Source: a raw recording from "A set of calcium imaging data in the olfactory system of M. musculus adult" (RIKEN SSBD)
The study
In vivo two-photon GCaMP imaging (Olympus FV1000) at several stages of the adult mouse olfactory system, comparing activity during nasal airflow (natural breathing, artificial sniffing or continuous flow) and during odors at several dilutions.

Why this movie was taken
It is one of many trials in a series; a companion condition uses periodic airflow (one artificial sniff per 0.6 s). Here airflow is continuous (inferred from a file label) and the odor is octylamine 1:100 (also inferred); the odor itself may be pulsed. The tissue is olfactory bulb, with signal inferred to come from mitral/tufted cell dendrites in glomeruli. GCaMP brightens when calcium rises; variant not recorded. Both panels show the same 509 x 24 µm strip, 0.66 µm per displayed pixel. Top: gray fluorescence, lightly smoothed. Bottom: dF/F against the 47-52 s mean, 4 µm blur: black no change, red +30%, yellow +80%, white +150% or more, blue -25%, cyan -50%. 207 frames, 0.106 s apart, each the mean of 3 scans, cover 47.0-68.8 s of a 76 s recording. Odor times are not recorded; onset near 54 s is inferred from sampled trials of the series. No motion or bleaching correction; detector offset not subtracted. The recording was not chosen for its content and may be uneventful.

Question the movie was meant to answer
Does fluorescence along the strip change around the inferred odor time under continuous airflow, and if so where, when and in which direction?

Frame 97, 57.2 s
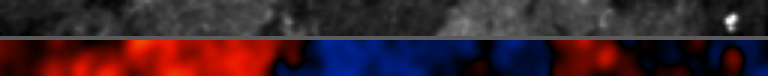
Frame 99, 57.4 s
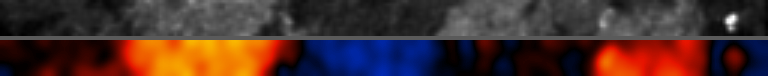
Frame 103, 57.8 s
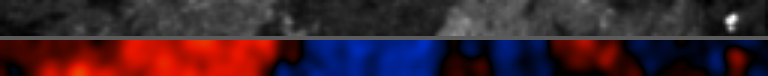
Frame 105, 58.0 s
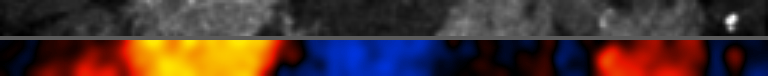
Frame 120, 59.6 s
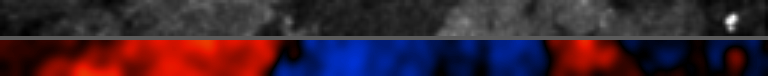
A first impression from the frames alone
Two sets of glomeruli alternate half a cycle apart during the 0.6 s rhythm. Seen: when the larger glomerulus and far domain are up (57.4, 58.0, 59.8 s), the patch is near or below baseline and the dome is usually weaker. When the far domain falls (57.2, 57.8, 59.6 s), patch and dome rise to about 15-29%. The members of each set are not neighbours: the dome adjoins the larger glomerulus and the patch adjoins the far domain. Each weak responder therefore alternates with a strong one beside it. The notes report the same phase in the repeat trial. Inference: local inhibition between adjacent glomeruli, or receptors tuned to the falling part of each odor pulse, could form a two-phase code under steady flow. Latency differences within a sniff are well known, so the new part would be the paired neighbour alternation.

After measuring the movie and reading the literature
One small glomerular patch brightens between odor pulses
In one strip of one mouse olfactory bulb, a small patch brightened between the odor-driven peaks of the region beside it in 17 of 18 gaps over two steady-airflow trials, but the strip as a whole shows a spread of timings rather than two alternating teams, and the cause is untested.

The cause and any neighbour rule cannot be tested here: there are no valve times, one pulse interval and one 24 µm strip. What can be counted is this. During octylamine in steady airflow a small patch is brighter midway between far-domain peaks than at those peaks in 17 of 18 gaps over two trials, and in 35 of 36 over all four trials. All four view the same strip, so this is one patch. Slid pre-odor grids give a median of 4-5 of 9, but one reached 9 of 9 in movie 37, so the claim also needs the phase fit and the borders.

Those support it. The patch lags the far domain by 206±16 deg in movie 37 and 202 deg in 38. The lag flips within 6-12 pixels at both borders, and survives subtraction of the strip below. Image shift at the rhythm is about 0.1 pixel in 37. Averaging three scans coarsens timing but would not create a sharp-edged opposite phase. Against a strict half cycle, the lag wanders from 149 to 263 deg along the trains, and the periodic trials give 149-167 deg, where the bright neighbour is only about a quarter to a third of a cycle away.

The two-team picture fails. The large glomerulus follows the far domain by 70 deg, and others sit near 347 and 257 deg. The dome rises in 8 of 9 gaps in both trials, but in only 6 and 5 once tissue outside it is subtracted. That tissue oscillates similarly, while the same subtraction shows the dome's first and post-odor responses plainly. One of two proposed pairs remains, which is no basis for a pairing rule.

The mechanism is open, and the added test narrowed it less than I first thought. A fixed delay fitted during the train predicts the offset with the wrong sign in 37, 38 and 39; an inverted copy of the far signal has the right sign but barely beats a constant. Within the train the delayed models fit better, and the first patch peak suits a fixed delay. Rise on odor withdrawal and late excitation are about equally likely.

The likely source paper, on phase coding, could not be opened. The nearest paper opened (PMC6597857) reports diverse latencies and rare phasic suppression per inhalation; others report suppression matched by input (PMC8059884) and cells preferring falling concentration (PMC6397952). What is left is one pulse-gap patch between pulse-locked neighbours: a new case of known phase diversity, not a two-phase code.

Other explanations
(a) Two-phase neighbour code (first reader): about 5%. Only 1 of 2 proposed pairs holds (patch-far); the large glomerulus is 70 deg off far, and the dome-large lag is 124 deg with the dome mostly inseparable from background.
(b) Lateral inhibition between adjacent glomeruli: about 15%, a subset of withdrawal. For: sharp border, rise at offset, inverted bright predicts offset (r 0.68 and 0.91 in 37, 38). Against: error no better than a constant in 38 (0.20 vs 0.19); in 39 and 40 bright grows from 16% to about 54% while the patch goes only from 14-15% to 19-20%; inverted bright fails in 39 (offset r -0.43).
(c) Off-response or reduced suppression in sensory input: about 25%. For: late offset peak. Against: same weak model error. Not separable from (b) here.
(d) Late excitatory drive, possibly not of fixed latency: about 40%. For: better in-train fit, first-pulse delay. Against: offset peak 0.4-0.6 s later than predicted in 37 and 38.
(e) Motion, detector undershoot, light spill: under 5% for the patch. Horizontal shift at the rhythm is 0.09 px (off level 0.04) in 37 and 0.16 px at one edge in 40, small but above their off levels; the bead has 4% modulation (off 1.1%) in 38 and about 1% in 37. No undershoot beside the brighter large glomerulus. For the dome in 37 and 38, diffuse or out-of-focus signal is about 75% likely.
(f) About 15%: none of these.

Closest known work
NEAREST OPENED: PMC6597857 (keyword passages): artificial inhalation with two-photon imaging; mitral/tufted responses have a range of latencies and durations, and phasic inhalation-linked suppression exists but is rare. Same: diverse timing per inhalation. Differs: single slow inhalations, no odor pulses in steady flow. LEFT AS NEW, at most: one patch active between pulses, flanked by two domains active with the pulses; not seen in the passages read.
Others opened by keyword passages:
PMC8059884: glutamate input to M/T cells varies by glomerulus; suppressive calcium responses nearly always matched suppressed input. Bears on cause (c); differs: no alternation in the passages read.
PMC6397952: some M/T cells prefer odor decrements, like OFF cells. Differs: spikes, sniff-to-sniff steps, not glomerular maps.
PMC7378796: preferred sniff phase across glomeruli in OSN terminals. Differs: breathing.
PMC6367436: strong lateral inhibition scarce, from unorganised glomeruli. Differs: optogenetic spots.
PMC8127944: M/T glomeruli in plumes; notes diffuse dendritic fluorescence, as at the dome here.
PMC7485133: review; mitral cells fire later in the breathing cycle than tufted cells.
PMC3610170: only references found.
Not opened: PMC3578271 (abstract opening): juxtaglomerular neurons code odor onset and offset.

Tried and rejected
Two-set alternation: rejected by the phase map and the 70 deg large-far lag. Dome as a clean counter-phase glomerulus in 37/38: not supported (6 and 5 of 9 gaps after subtraction). Fixed delay of far as the sole cause: wrong sign at offset, yet it fits the train and the first pulse, so not excluded. Inverted far or bright as sole cause: right sign at offset in 37 and 38 but little or no error gain over a constant. Duplicate frames: none; saturation about 0.03% of pixels in 37. Pre-odor 0.6 s rhythm: no reliable one in 37/38, while the same fit finds it in 39/40 (14-29%).
DATA PREPARATION: each frame averages three scans, giving about 5.7 samples per cycle, so lags finer than about 0.05 s are not resolved, but averaging cannot create opposite phases with sharp borders. The 4 µm blur and colour baseline were avoided by using the gray panel, which is itself lightly smoothed and quantised. The 24 µm strip may show only part of each domain and the tail after 68.8 s is missing. Raw 28 Hz scans were not available.

